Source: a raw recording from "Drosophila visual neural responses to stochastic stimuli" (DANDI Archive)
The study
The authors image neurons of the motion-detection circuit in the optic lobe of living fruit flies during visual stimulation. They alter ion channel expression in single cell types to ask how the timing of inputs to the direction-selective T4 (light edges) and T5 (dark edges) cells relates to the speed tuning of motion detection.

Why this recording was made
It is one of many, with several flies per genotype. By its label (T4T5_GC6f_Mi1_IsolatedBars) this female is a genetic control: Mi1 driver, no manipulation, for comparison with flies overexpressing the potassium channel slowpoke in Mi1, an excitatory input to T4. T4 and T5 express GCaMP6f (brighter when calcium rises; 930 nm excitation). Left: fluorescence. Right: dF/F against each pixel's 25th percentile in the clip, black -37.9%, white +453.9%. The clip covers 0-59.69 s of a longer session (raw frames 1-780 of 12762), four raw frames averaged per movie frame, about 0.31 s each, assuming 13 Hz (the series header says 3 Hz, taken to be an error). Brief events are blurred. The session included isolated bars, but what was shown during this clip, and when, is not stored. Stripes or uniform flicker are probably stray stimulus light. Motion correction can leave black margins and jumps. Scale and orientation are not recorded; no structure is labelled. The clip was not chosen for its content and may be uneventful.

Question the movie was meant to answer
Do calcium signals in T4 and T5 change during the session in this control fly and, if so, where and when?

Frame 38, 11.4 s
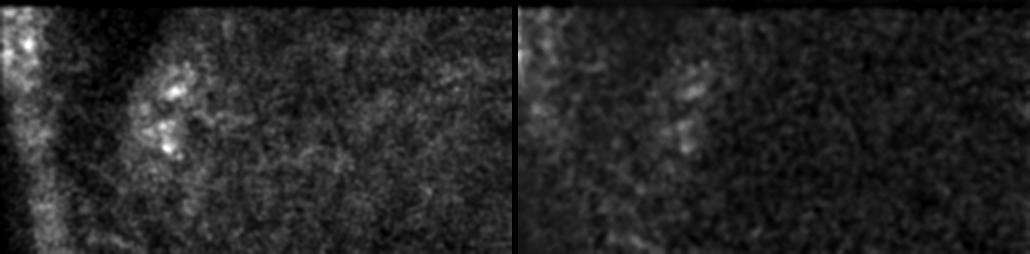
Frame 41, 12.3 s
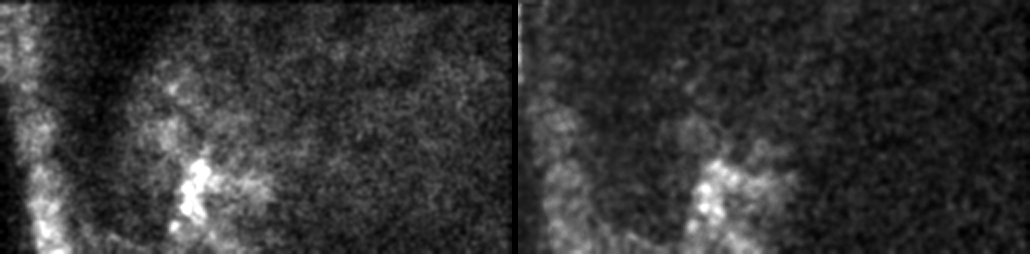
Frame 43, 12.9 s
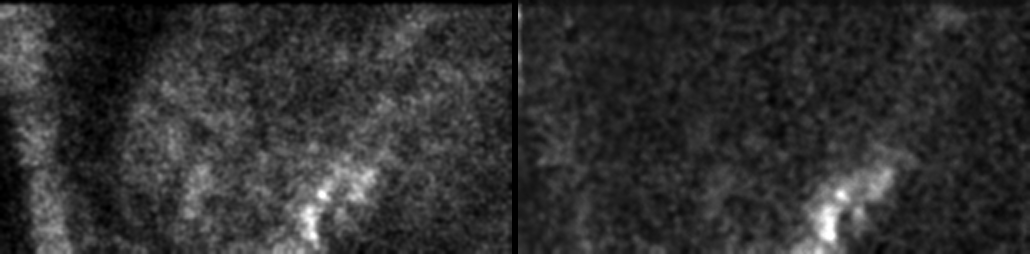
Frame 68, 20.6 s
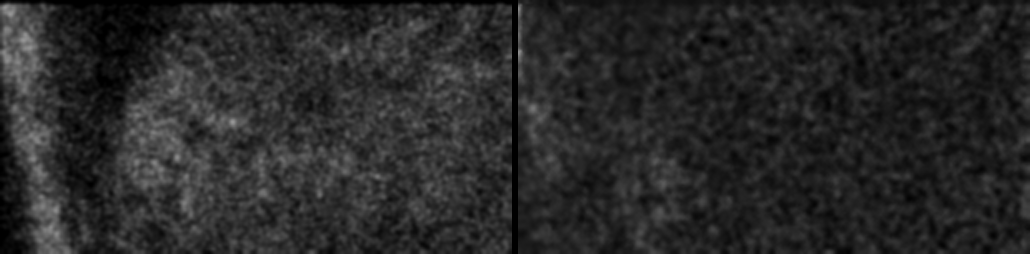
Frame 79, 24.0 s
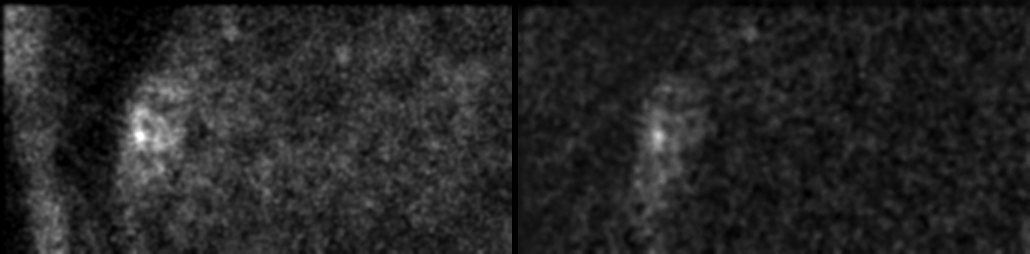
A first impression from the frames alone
Opposite sweeps seem to run in parallel, laterally displaced bands, like adjacent direction-tuned layers. Seen: the first and second sweeps run from the margin to the far side, the third and fourth in reverse. In the sheets the deep band at 13.5 and 25.5 s is roughly parallel to the track at 33.8-34.2 and 46.2-46.8 s but appears shifted to one side, with partial overlap. Established: T4/T5 terminals with opposite preferred directions occupy separate lobula plate layers. Inference: this one plane may cut two oppositely tuned layers, so activity alone could mark their boundary. My summary stressed overlap; the displacement was not measured.

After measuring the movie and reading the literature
Opposite motion directions light up neighbouring layers
In this fly, both waves of activity travelling one way run along one curved strip and both waves travelling back run along a strip beside it, as expected if neighbouring brain layers respond to opposite directions of motion.

Three tests that would settle layer identity cannot be run: the stimulus log, a layer marker and later session repeats are not available. What follows is therefore a measured displacement plus an inferred cause.

Four waves of calcium activity cross the neuropil. The first two start at the left lobe and run to the far right; the last two run back. In 4 of 4 sweeps the band matches the direction of travel. Across the oblique limb the forward waves are centred near +13 native pixels and the return waves near -8, a gap of 21 pixels, while waves in the same direction agree within 1 pixel. Half-maximum footprints barely overlap between directions (0.00-0.04) and overlap moderately within them (0.30-0.42). The bands form nested U shapes across the neuropil.

The match is not perfect. The gap narrows from 27 to 13 pixels along the limb, sweeps 1 and 2 differ by about 3 pixels in block means, and 18% of active pixels change sign between pairs.

Processing did not create the gap: it is 20-22 pixels in either panel, with mean or maximum projection, registered or not. The clip's four-frame averaging smears a wave along its path but should not push it sideways (inference). Direction is confounded with time, since both forward waves come first. However, quiet-period anatomy moves by at most one pixel and epochs correlate at 0.93-0.99.

Event times match across the movies, so a shared stimulus is likely. The split appears in four of five other movies, fully in two. In rec_15982704 comparisons with sweep 4 fail, and in rec_15982437 only part of the field separates. The fifth, rec_15983094, does not show it: its sweeps are sparse and one offset has the wrong sign.

The likely cause, about 90%, is that the plane crosses two oppositely tuned lobula plate layers. That arrangement is known. The nearest opened paper, PMC5047565, images T4/T5 terminals and finds direction-specific sublayers. PMC5582866 and PMC8769539 give the layer assignments.

In this movie the far-left strip, probably T4 dendrites, rises in waves 1 and 3 only, suggesting a light and a dark edge in each direction. One further event occupies a third, inner band. Layer numbers, visual direction and edge polarity remain untested.

The source paper could not be opened; its abstract does not mention the layers. The observation stands and its interpretation is well supported, but nothing biological is new.

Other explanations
1. Drift or focal shift between the two halves (about 2%). For: direction is confounded with time in every movie, and three other movies have large jumps. Against: about 21 px is needed and quiet anatomy moves by at most 1 px here. In the other movies registered anatomy moves by 0-1 px per axis, except 3 px across in the last epoch of rec_15982328.
2. Different screen elevation, shifting the response within one layer (about 4%). For: it cannot be excluded without the stimulus log. Against: travel reverses along the same axis, the bands are nested U shapes, and pixel preference carries across the two pairs.
3. One band is lobula (T5 dendrites), the other lobula plate (about 3%). Against: a dark-edge-only band should be silent in one member of each pair, yet each band responds in both members. This relies on the inferred light/dark pairing.
4. Display scaling, projection or stray light (<1%). Against: same result in both panels, with mean or maximum projection, unregistered or registered.

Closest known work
Nearest opened: PMC5047565 (passages). Same: two-photon GCaMP imaging of T4/T5 terminals; cardinal motion directions activate specific sublayers of the lobula plate, described there as previously reported. Differs: gratings and GCaMP5; its focus is diagonal motion. Left as new here: nothing biological, only the same arrangement visible in single sweeps of archived, unlabelled data.
- PMC8769539 (opened, passages): T4/T5 tuning mapped onto layers A-D, A front-to-back and B back-to-front on average; differs in six subtypes, many planes, 14 flies.
- PMC5582866 (opened, passages): states layer 1 front-to-back, 2 back-to-front, 3 up, 4 down, crediting Maisak et al. 2013; differs in testing the mechanism of direction selectivity.
- PMC5737883 (opened, passages): mentions four directionally tuned layers; no layer map.
- PMC3830704 (Maisak et al. 2013): not in the open collection, known here only through the papers above.

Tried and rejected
- Drift or focal shift as the cause: rejected for this movie and unlikely in the others.
- Projection, registration or display panel as the cause: rejected; gap 20.2-22.5 px in all six variants.
- Same-direction pairs as a control: whole-limb offsets under 1 px; block means -3.4 and +1.3 px.
- First registration of the three jumpy movies hit its search limit in 23-153 frames; redone with a wider range.
- rec_15982704: comparisons with sweep 4 failed (sweeps 2-4 IQR -22 to +24, 58% positive; 1-4 likewise), apparently from a second structure.
- rec_15982437: sweeps 1 and 3 share a bright left patch (map correlation 0.76), so only the band to its right separates.
- rec_15983094: sweeps 1-3 gave -15 px, the wrong sign, with wide scatter; weak correlations within a direction too (0.14, 0.37). Not counted as a repeat.
- Travel direction was weakly or not measurable in several sweeps elsewhere: rec_15982704 sweep 2 (0.01) and 4 (-0.47); rec_15983094 sweep 1 (0.36) and 4 (0.12). It was not measured in rec_15982328.

